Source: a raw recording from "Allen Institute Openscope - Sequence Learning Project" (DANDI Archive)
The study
Head-fixed mice on a running wheel passively watch three 2 s natural movie clips (A, B, C) while a multi-plane two-photon microscope images four visual cortical areas at two depths each. The study asks whether neurons come to predict a learned sequence, and whether this is common to several areas.

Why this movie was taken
It is one of many recordings, not chosen for its content. Clips and grey screen came in random order, after three A-B-C training sessions. Awake male mouse 683238, 103 days old, Cux2-CreERT2;Camk2a-tTA;Ai93(TITL-GCaMP6f); anteromedial visual cortex (AM), 173 µm deep, 28 min into the session. GCaMP6f in upper-layer excitatory neurons brightens when a cell fires. Left: fluorescence, fixed contrast. Right: dF/F against each pixel's median in this clip, 0% (black) to +112% (white), so decreases are not shown; flickering speckle is noise. 142 frames, about 0.42 s apart, 0 to 59.32 s, each averaging four raw frames; smoothed, shrunk, motion-corrected by the authors. Pixels 1.2 µm. Stimuli change every 2 s from 0.8 s; grey begins at -1.2, 4.8, 14.8, 26.8, 38.8, 52.8 and 54.8 s. Recorded running speed is 0 throughout.

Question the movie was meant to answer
What activity, if any, appears in this field during the clips and grey screen, where and when, and does it relate to stimulus timing?

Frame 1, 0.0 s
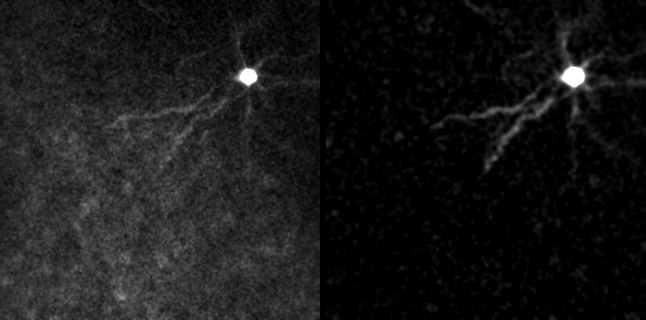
Upper-layer excitatory neurons in AM, a higher visual area, integrate visual and recurrent cortical input on their dendrites. When they spike, voltage-gated calcium channels open, calcium binds GCaMP6f and the cell brightens; the signal then fades over some hundreds of milliseconds, longer after a burst, so it reports recent firing rather than single spikes. The experiment asks whether such cells follow the clips, the grey screen or a learned order, or fire independently of them.

One neuron is already strongly active. Its soma reaches the display ceiling in both panels, and because dF/F is measured against the clip's own median, this is a calcium rise and not just heavy indicator expression. Calcium is also raised along several dendrites, two of them running far from the soma, probably because a burst of action potentials is propagating back into them; local synaptic or dendritic calcium entry could add to it. Elsewhere the neuropil glows diffusely with no comparable rise, so other cells are silent, weakly labelled or out of the plane.

Grey began 1.2 s earlier, so this event falls within grey. Its onset precedes the movie, so it could be a response to grey, a late response to the preceding stimulus, or spontaneous firing.

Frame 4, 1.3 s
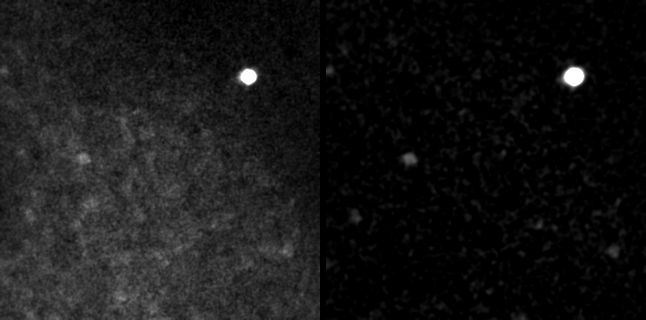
The neuron's burst is probably ending, with calcium cleared from its thin dendrites before its soma. The long branches dim slightly by 0.4 s; by 0.8 s only short stubs remain, and at 1.3 s the soma stands alone. Dendrites have more membrane per unit volume, so pumps and exchangers can lower their calcium faster, while the larger soma holds its load longer. Because the soma still saturates the display, a partial fall or continued low-rate firing there would be hidden. The texture of the surrounding neuropil stays the same, so clearance explains the loss of the thin branches better than a change of focus.

The dimming starts before clip A begins at 0.8 s, so the clip did not trigger it. A soma near the lower right edge brightens weakly at 0.8 s, at the clip's onset. By 1.3 s, 0.5 s into the clip, a different set begins to rise: a mid-left soma, one at the field edge level with the first neuron and one far below it. This timing fits visual drive, but a single presentation cannot separate it from spontaneous firing.

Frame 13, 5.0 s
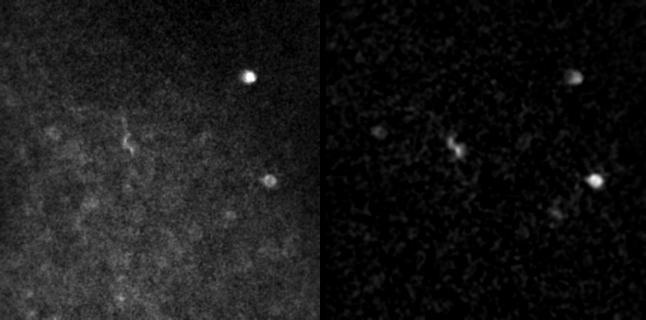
Clip A drives a first volley of upper-layer neurons in staggered order, while the first neuron slowly clears its calcium load. Its soma leaves the display ceiling by about 3.4 s and keeps fading, with its dendrites dark. That decline takes seconds, longer than GCaMP6f alone usually needs after brief firing, so it suggests a heavy load or tapering spikes.

Within clip A, the edge soma level with the first neuron and one of two lower somata peak at 1.7 s. The other lower soma and one near the first neuron peak at 2.1 s, 1.3 s into the clip; a mid-field soma follows at 2.9 s, just as clip C starts. Different peak times suit cells driven by successive scenes, but this is one presentation. Clip C, from 2.8 s, brings a far-corner soma at 3.8 s and two weak upper-left sites at 4.6 s.

At 5.0 s a ring-shaped soma and a short, crooked process away from it are active. The ring fits GCaMP excluded from the nucleus; the process is probably a dendrite of an out-of-plane cell. Both are dark at 4.6 s, so their rise straddles grey onset at 4.8 s, and a response to that change is possible.

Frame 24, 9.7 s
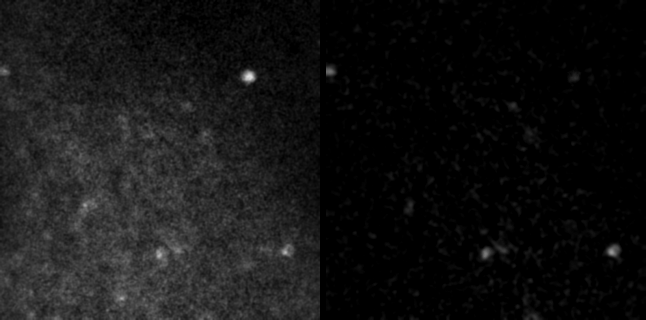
The same three neurons that answered clip A first answer it again, the first sign of a stimulus-locked response in this field. Clip A returns at 8.8 s, and by 9.7 s the edge soma level with the first neuron and both lower somata are active, 0.9 s into the clip, exactly as at 1.7 s. They were dark through clip C and grey in between, so selectivity for a scene in A is likelier than chance.

During grey, the ring-shaped soma fades over about 2.5 s, as expected when calcium clears after a burst, while the crooked process goes dark by 5.9 s and returns briefly at 7.2 s, after clip C begins. The far-corner soma fires again, peaking at 6.3 s, and one near it peaks at 6.7 s; both began in grey, so the far-corner cell is not tied to clip C alone.

The first neuron brightens again by 6.7 s, still in grey, peaks at 7.2 s, then declines to near its median by 9.7 s. Its slow decay therefore included renewed firing, not clearance alone. It remains bright in raw fluorescence, consistent with high indicator level or resting calcium.

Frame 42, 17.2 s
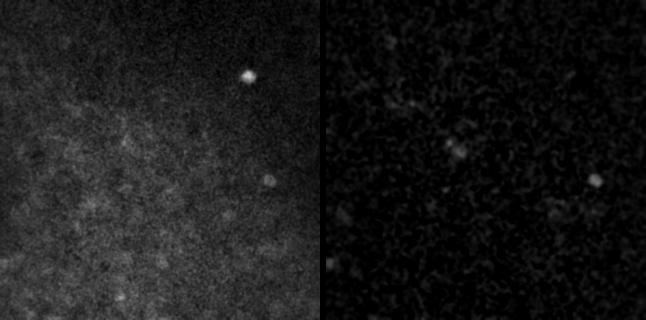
Two clip A presentations in a row drive the same upper-layer neurons each time, and clip B then brings in a different one. The soma near the first neuron peaks at 10.1 and 12.2 s, 1.3 and 1.4 s after the two A onsets, matching its 2.1 s peak in the first A. The edge soma is active at 11.4 s and the far lower soma at 10.1 and 11.8 s, while the mid-field soma rises weakly at 10.9 and 12.6 to 13.0 s, around each A's end. Timing repeats well, but strength varies. The other lower soma, weak in the second of these A clips, also fires at 14.7 s, late in clip B, so it is less selective.

During clip B, from 12.8 s, an upper-left soma not seen in A brightens at 13.5 s and more at 14.7 s, with calcium raised nearby, probably in dendrites.

At 16.0 s, 1.2 s into grey, no soma stands out, but the first neuron rises slightly at 16.4 and 16.8 s, again late in grey. By 17.2 s, 0.4 s into the next clip B, the ring-shaped soma and the crooked process are active together, as at 5.0 s.

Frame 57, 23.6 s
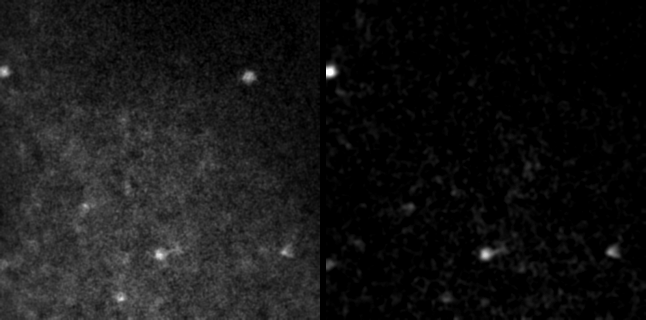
Clip B repeats and the upper-layer population answers with partly the same cells, then clip A recalls its own set. The ring-shaped soma and crooked process, active at 17.2 s, are dark at 18.5 s and return together and brighter at 19.4 s, 0.4 and 0.6 s into two B clips. They also fired at grey onset at 5.0 s and were silent in the first B, so they may signal a transition rather than B itself. The upper-left soma glows weakly in both B clips, as in the first. Neuropil texture is steady, so these joint appearances are activity, not focus.

The first neuron brightens briefly at 18.1 s, 1.3 s into a clip B, without visible dendrites. An edge soma saturates at 17.7 and 21.0 s and stays active, on and off, to 22.7 s, spanning B and C, which suggests prolonged firing. In clip C at 21.5 s a lower-corner soma reaches the ceiling and is dark by 22.7 s.

At 23.6 s, 0.8 s into the fourth clip A, the edge soma level with the first neuron saturates and both lower somata are active, one with a short calcium-filled process, probably its proximal dendrite. This edge soma has now fired in every A.

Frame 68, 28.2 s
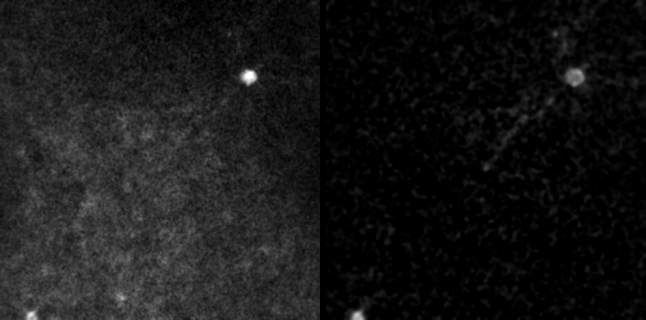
Clip A finishes its sequence, and the first neuron then fires again within grey. At 24.0 to 24.4 s the two lower somata and then the soma near the first neuron peak, 1.2 to 1.6 s into A, and the mid-field soma peaks at 24.8 s as A gives way to C. The order repeats that of the earlier A clips, so these cells probably follow successive scenes of A. Their fluorescence falls over two or three frames with steady neuropil texture, as expected when short bursts end. Clip C from 24.8 s recruits only weak somata.

The field is quiet at 27.3 s, 0.5 s into grey. By 28.2 s the first neuron's soma and a long dendrite brighten together, as at the movie's start, probably through back-propagating spikes. A soma cut by the bottom edge is also strongly active. The first neuron has now been active late in all four grey periods, though only weakly at 16.4 to 16.8 s, usually rising 1.4 to 1.9 s after onset. That suggests a delayed response to grey; the variable delay, and its brief firing in clip B at 18.1 s, leave spontaneous firing possible.

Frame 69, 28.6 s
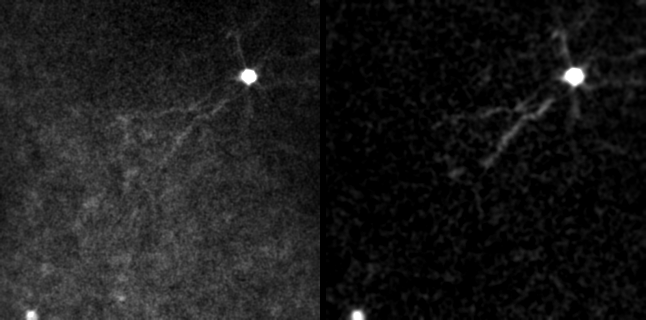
The first neuron is now firing an intense burst, and calcium is rising across much of its dendritic tree. Within 0.4 s its soma climbs from moderate to the display ceiling, the long dendrite brightens further, and branches on several sides appear, including a second long one beside the first. Such a broad rise together with the soma fits back-propagating spikes better than input to one dendrite, although frames this slow cannot show the direction of spread. The long branch looks detached near the soma, probably because it passes out of plane there.

The surrounding neuropil barely changes, so a depth shift is unlikely to explain the rise. The edge soma also brightens to saturation, so at least two cells are active together.

This burst began before the clip at 28.8 s. In the first grey period this neuron was already dimming 1.6 s after onset; here it is still rising at 1.8 s, so any locking to grey is loose, and spontaneous firing remains plausible.

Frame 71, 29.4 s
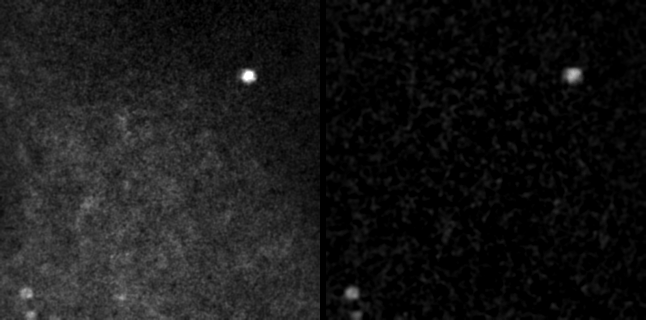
The first neuron's burst has ended, and its calcium is falling in the same order as in the opening event, dendrites first and soma later. All the branches are dark by 29.0 s, while the soma is still near the display ceiling and drops to a moderate level only by 29.4 s. The neuropil keeps its texture through this step, so rapid clearance from thin processes is a better explanation than lost focus.

The decline spans the onset of clip C at 28.8 s, so the clip might have suppressed firing, but the first burst began dimming before its clip, and a burst ending by itself is equally possible.

The bottom edge soma also fades, mostly after 29.0 s. The far-corner soma, its neighbour, becomes active at 29.4 s, 0.6 s into the clip. The same cell fired 1.0 s into the first clip C, at 3.8 s, but it was silent in the C clips at 20.8 and 24.8 s and also fired in grey at 6.3 s, so any preference for C is unreliable.

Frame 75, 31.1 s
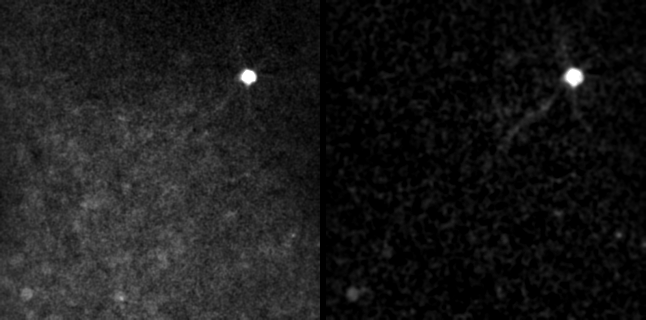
The first neuron bursts again, this time during a clip rather than grey, which weakens the idea that it responds only to grey. Its soma loses calcium slowly until 30.7 s, then jumps to the display ceiling by 31.1 s, with calcium raised in a long dendrite and in shorter branches on other sides, again as expected for back-propagating spikes. This rise falls between the last sample before the second of two C clips, at 30.8 s, and 0.3 s after its onset, so a fast visual response is possible. However, no earlier C onset triggered such a burst, so simple selectivity for C is unlikely, and spontaneous firing or leftover excitability from the burst 2.5 s before is more plausible.

The far-corner soma saturates at 29.9 s, 1.1 s into the first C, and stays bright at 30.3 s, then fades from 30.7 s, before the stimulus changes. It probably fired through the middle of that clip and then stopped. Its fading while the first neuron brightens argues against a shared depth shift. Another soma brightens at 29.9 s only, too briefly to interpret.

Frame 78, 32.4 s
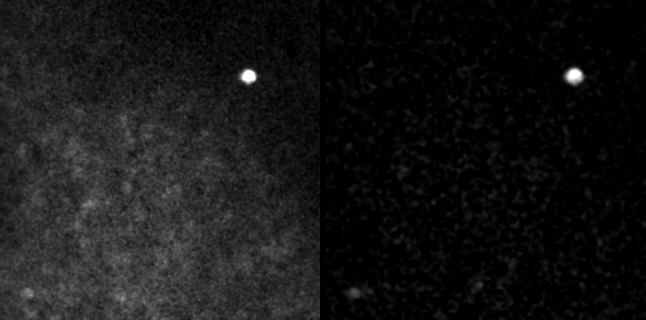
The first neuron's burst probably ends partway through this clip, and its calcium again lasts longer in the soma than in the dendrites. At 31.6 s the soma is still at the display ceiling and calcium remains raised in the branches, but the first long dendrite is fainter and patchy while a second long one and the branch on the opposite side are clearer, suggesting uneven calcium among branches. By 32.0 s all are dark, with neuropil texture unchanged, and the soma visibly begins to fade only at 32.4 s because saturation hides the start of its decline.

The dendrites go dark about 1.2 s into clip C, with no stimulus change then, so a burst can end without a new clip suppressing it.

The far-corner soma, still weak at 31.1 s after its last event, peaks again at 32.0 s, 1.2 s into this clip C, and fades by 32.4 s. It peaked 1.1 s into the previous C and 1.0 s into the first, so a response to one scene of C is possible, although it has skipped other C clips and fired once in grey.

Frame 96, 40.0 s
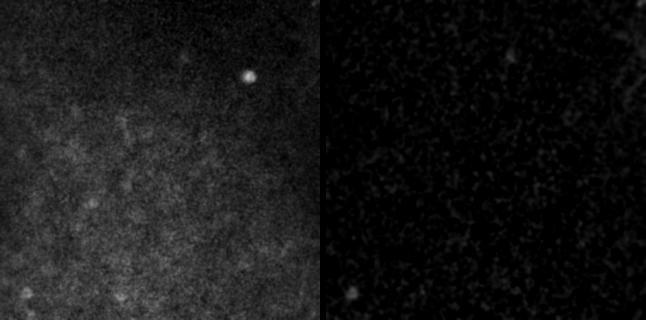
The first neuron finally clears the calcium left by its last burst, while clip A again drives its own cells. The first soma falls from the display ceiling to a moderate level by 33.7 s and reaches its median by about 37.4 s, with only a small step up at 34.9 s and its dendrites dark. Five seconds is longer than GCaMP6f usually needs after brief firing, so a heavy calcium load or tapering spikes is likely.

In the fifth clip A, from 34.8 s, the edge soma level with the first neuron is active at 35.3 and 35.8 s, the soma near the first neuron at 36.2 s and the mid-field soma at 36.6 to 37.0 s, in the usual order. The lower two barely respond, so the timing is stable but the strength is not. In clip B the upper-left soma glows weakly at 37.4 to 37.9 s, as in each earlier B, and the far-corner soma peaks at 38.3 s, so it does not prefer C alone.

In grey from 38.8 s the first neuron stays quiet. A faint upper soma is active from 39.1 to 40.0 s, the far-corner soma rises a little at 40.0 s, and a weak edge signal appears.

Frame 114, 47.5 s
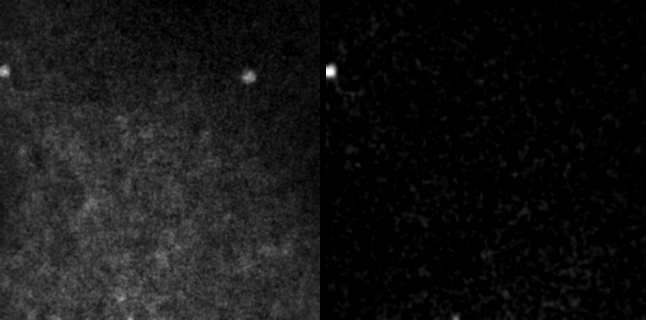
The upper-layer population is nearly silent through the end of grey and three C clips in a row, until clip A returns and its earliest responder fires strongly. In the C clips the far-corner soma gives one modest event at 41.7 s, 0.9 s in, and a fainter one at 44.2 s, while a bottom-edge soma is active at 42.9 s and again weakly later. Clip C therefore recruits few of these cells, and repeating it does not add more.

At 47.5 s, 0.7 s into clip A, the edge soma level with the first neuron reaches the display ceiling, having been dark at 47.1 s. It has now fired 0.6 to 1.0 s into all six A clips and in no B, C or grey, so a visual response to an early scene of A explains it far better than spontaneous firing. Another lower soma, bright at 47.1 s only, is not part of that pattern.

The first neuron stays near its median throughout, showing that it can remain quiet across several clip changes. A faint, diffuse neuropil rise at 45.0 s, with unchanged texture, is probably shared synaptic or axonal activity.

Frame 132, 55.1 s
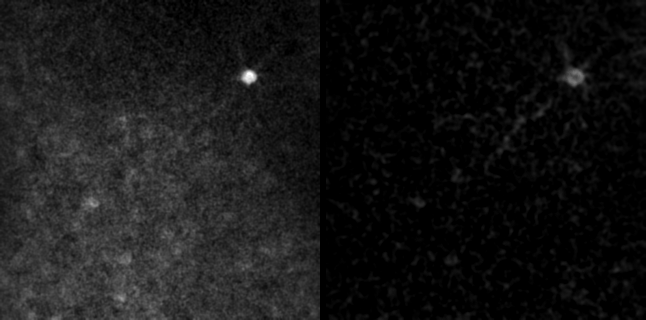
The first neuron fires again after more than 15 s near its median, and it does so during grey. At 53.9 s it is quiet; by 55.1 s its soma is bright, with calcium raised faintly in a long dendrite and in short branches on other sides, as expected for back-propagating spikes. The second grey presentation began 0.3 s earlier, but grey following grey should change little on screen, so that onset is an unlikely trigger. It has been clearly active in four of six grey periods and weakly in a fifth, but loose timing and its burst in a clip still allow spontaneous firing. The dF/F rise is strongest at the soma's rim, perhaps because nuclear calcium lags cytoplasmic calcium early in a burst.

Beforehand, clip A completes its usual sequence: the soma near the first neuron at 48.0 to 48.4 s, the far lower soma at 48.4 s and the mid-field soma at 48.8 s, as B begins. One other soma is active with it at 48.8 s. Upper-left activity is weak in this B. In clip C a lower soma fires at 50.9 s only, and after grey onset the faint upper soma active at 39.1 s returns at 53.0 to 53.9 s.

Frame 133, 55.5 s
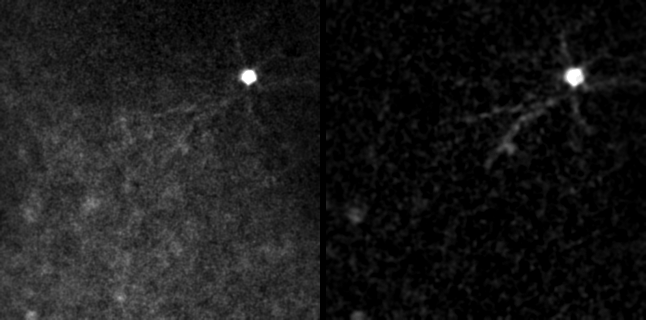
The first neuron's burst is building, and calcium has now risen across much of its dendritic tree. Within 0.4 s its soma climbs from moderate to the display ceiling, the faint long dendrite strengthens, and a second long one and branches on other sides become clear. The same branches filled in the bursts at 28.6 and 31.1 s, so this is probably the same process, back-propagating spikes, each adding calcium. A brighter knot partway along the long dendrite could be a branch point or local calcium entry. The soma's rim is no longer distinct, which fits calcium reaching the nucleus, but saturation could hide a remaining difference.

Two distant somata, one at the field's edge, become weakly active as another faint one fades, so a few cells are active together without a population-wide rise. The first neuron is still rising 2.7 s into continuous grey, later than in earlier grey periods, which further weakens any locking to grey onset and favours spontaneous firing.

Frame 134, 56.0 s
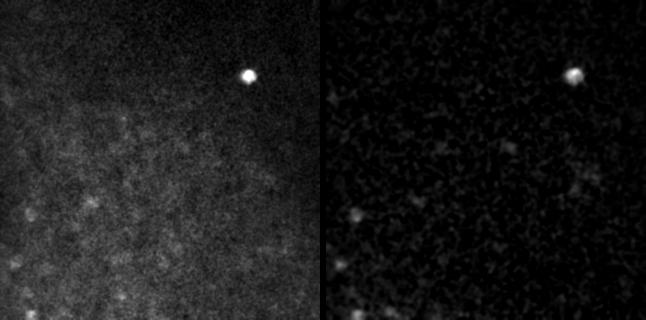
The first neuron's burst has probably ended within continuous grey, 0.8 s before the next stimulus at 56.8 s, so no new clip stopped it. All its long and short dendrites go dark within 0.4 s, while its soma leaves the display ceiling but stays bright, again consistent with faster calcium clearance in thin processes.

The soma falls sooner than after earlier bursts, when it stayed near the ceiling after the branches went dark, so this burst probably left a smaller calcium load. The knot on the long dendrite stays faintly visible in place after the dendrite itself is dark. It did not appear when the same dendrite filled at 0.0 and 28.6 s, so it more likely belongs to another cell lying along it than to the dendrite, although local calcium entry on this occasion is possible.

The two distant somata brighten further and a third appears between them, so these cells are probably firing during grey as the first one stops. Neuropil texture is unchanged, so the pattern is activity, not a shift of focus.

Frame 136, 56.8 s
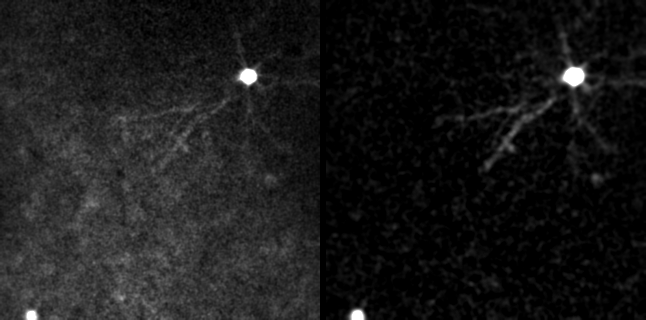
The first neuron fires a second burst within about a second of the last, so what looked like an ending at 56.0 s was probably only a pause. At 56.4 s its soma is still moderately bright and its dendrites are dark. By 56.8 s the soma is at the display ceiling and calcium fills both long dendrites and branches on other sides, the same tree as before, as expected for back-propagating spikes. The knot, still faint at 56.4 s with the dendrite dark, brightens again with it. Its absence in the bursts at 0.0 and 28.6 s makes a fixed branch point of this dendrite unlikely; another cell's process, or local calcium entry, fits better.

Clip A also starts at 56.8 s, but visual latency and indicator rise leave little time for it to cause this burst, and this neuron did not burst at most earlier A onsets. Firing that began in grey is more likely.

The bottom edge soma saturates by 56.4 s, so it fired during grey, as it did beside the first neuron at 28.2 s, while its two neighbours fade, arguing against a uniform population response.

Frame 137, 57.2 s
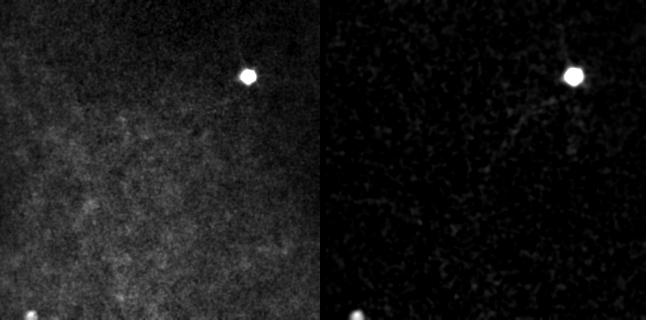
The first neuron's second burst has probably stopped or slowed, since its dendrites are losing calcium while its soma still holds a heavy load. Within 0.4 s the second long dendrite and the side branches go dark, and only faint, broken traces remain along the first long dendrite and the branch on the opposite side. These traces suggest calcium partway through clearance. The soma stays at the display ceiling, unlike at 56.0 s, perhaps because this burst added calcium to what was left from the one before; saturation could also hide a partial fall.

Clip A is only 0.4 s old, so it might have cut the burst short, but this neuron's bursts have ended in grey and in mid-clip too, so a self-limited burst is at least as likely.

The bottom edge soma dims, and a faint soma below the first neuron goes dark. Both fit calcium clearance, and the neuropil texture is normal. No cell responds to the clip yet, as expected, because the earliest cell driven by A has needed 0.6 to 1.0 s in each earlier presentation.

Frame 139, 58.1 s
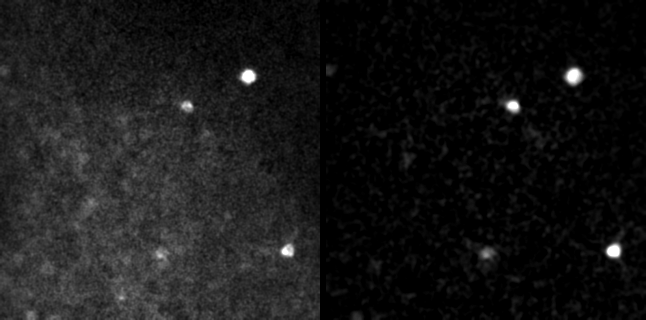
Clip A drives the same upper-layer neurons for the seventh time, in the same order, while the first neuron clears its second burst. The edge soma level with the first neuron reaches the display ceiling by 57.6 s, 0.8 s into the clip, and is faint by 58.1 s. By then the soma near the first neuron has gone from dark to saturation within 0.4 s, and the one far below it, barely visible at 57.6 s, also saturates, with a short process that is probably its proximal dendrite. The other lower soma brightens more weakly.

The edge soma and the soma near the first neuron have now fired in all seven A clips and in no B, C or grey, about 0.8 and 1.4 s after onset; the far lower soma fired clearly in six. Such fixed delays fit cells driven by successive moments of A. In V1, too, single neurons respond to a movie in sparse episodes with precise timing and variable strength (PMC8397750).

The first neuron's dendrites are dark by 57.6 s and its soma begins fading at 58.1 s, supporting the end of its burst. It takes no part in the A sequence.

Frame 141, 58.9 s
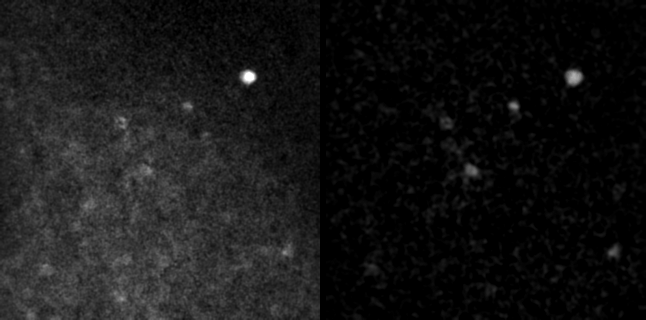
The late responders to clip A have stopped firing, and the last cell of the sequence takes over. The soma near the first neuron and the one far below it are still near the display ceiling at 58.5 s, then both fall to weak signals by 58.9 s. Clip C began only about 0.1 s earlier, leaving little time for it to silence them, so their firing ended within A, as it did at 24.4 to 25.2 s.

The mid-field soma brightens at 58.9 s, too soon to be driven by the new clip. It has peaked 2.0 to 2.2 s after onset in all seven A clips, whether A, B or C came next, and it sometimes starts rising before A ends. It therefore probably responds to A's last scenes, with the delay of visual transmission and the indicator. A response to A's disappearance, or to what usually follows it in training, is possible but is not tested here. A ring-shaped soma beside it is faintly active in this frame only.

The first neuron's soma fades more gradually, consistent with its heavier calcium load. Neuropil texture is steady, so focus does not explain these changes.

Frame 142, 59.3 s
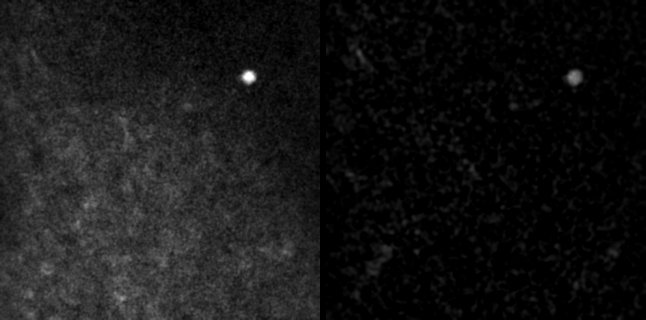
The upper-layer population is nearly silent again 0.5 s into the last clip, a C, with only the first neuron still carrying an obvious calcium load. Its soma dims slightly while its dendrites stay dark, continuing the slow clearance after its double burst. The soma near it drops to a trace, as expected for the end of a short burst.

The mid-field and lower edge somata fade within 0.4 s, as these cells did after earlier A clips, and the faint ring disappears. A thin process now shows weakly near where the ring was, and another, probably a dendrite, appears near the upper left corner. Both are close to the noise.

Over the minute, firing was sparse, with different cells in clips and grey. The first neuron's bursts leaned toward grey but kept no fixed delay. Clip A was different: several cells fired in a repeatable order each time it was shown, early, middle and late, so part of this field's activity is clearly tied to stimulus identity and time within the clip.

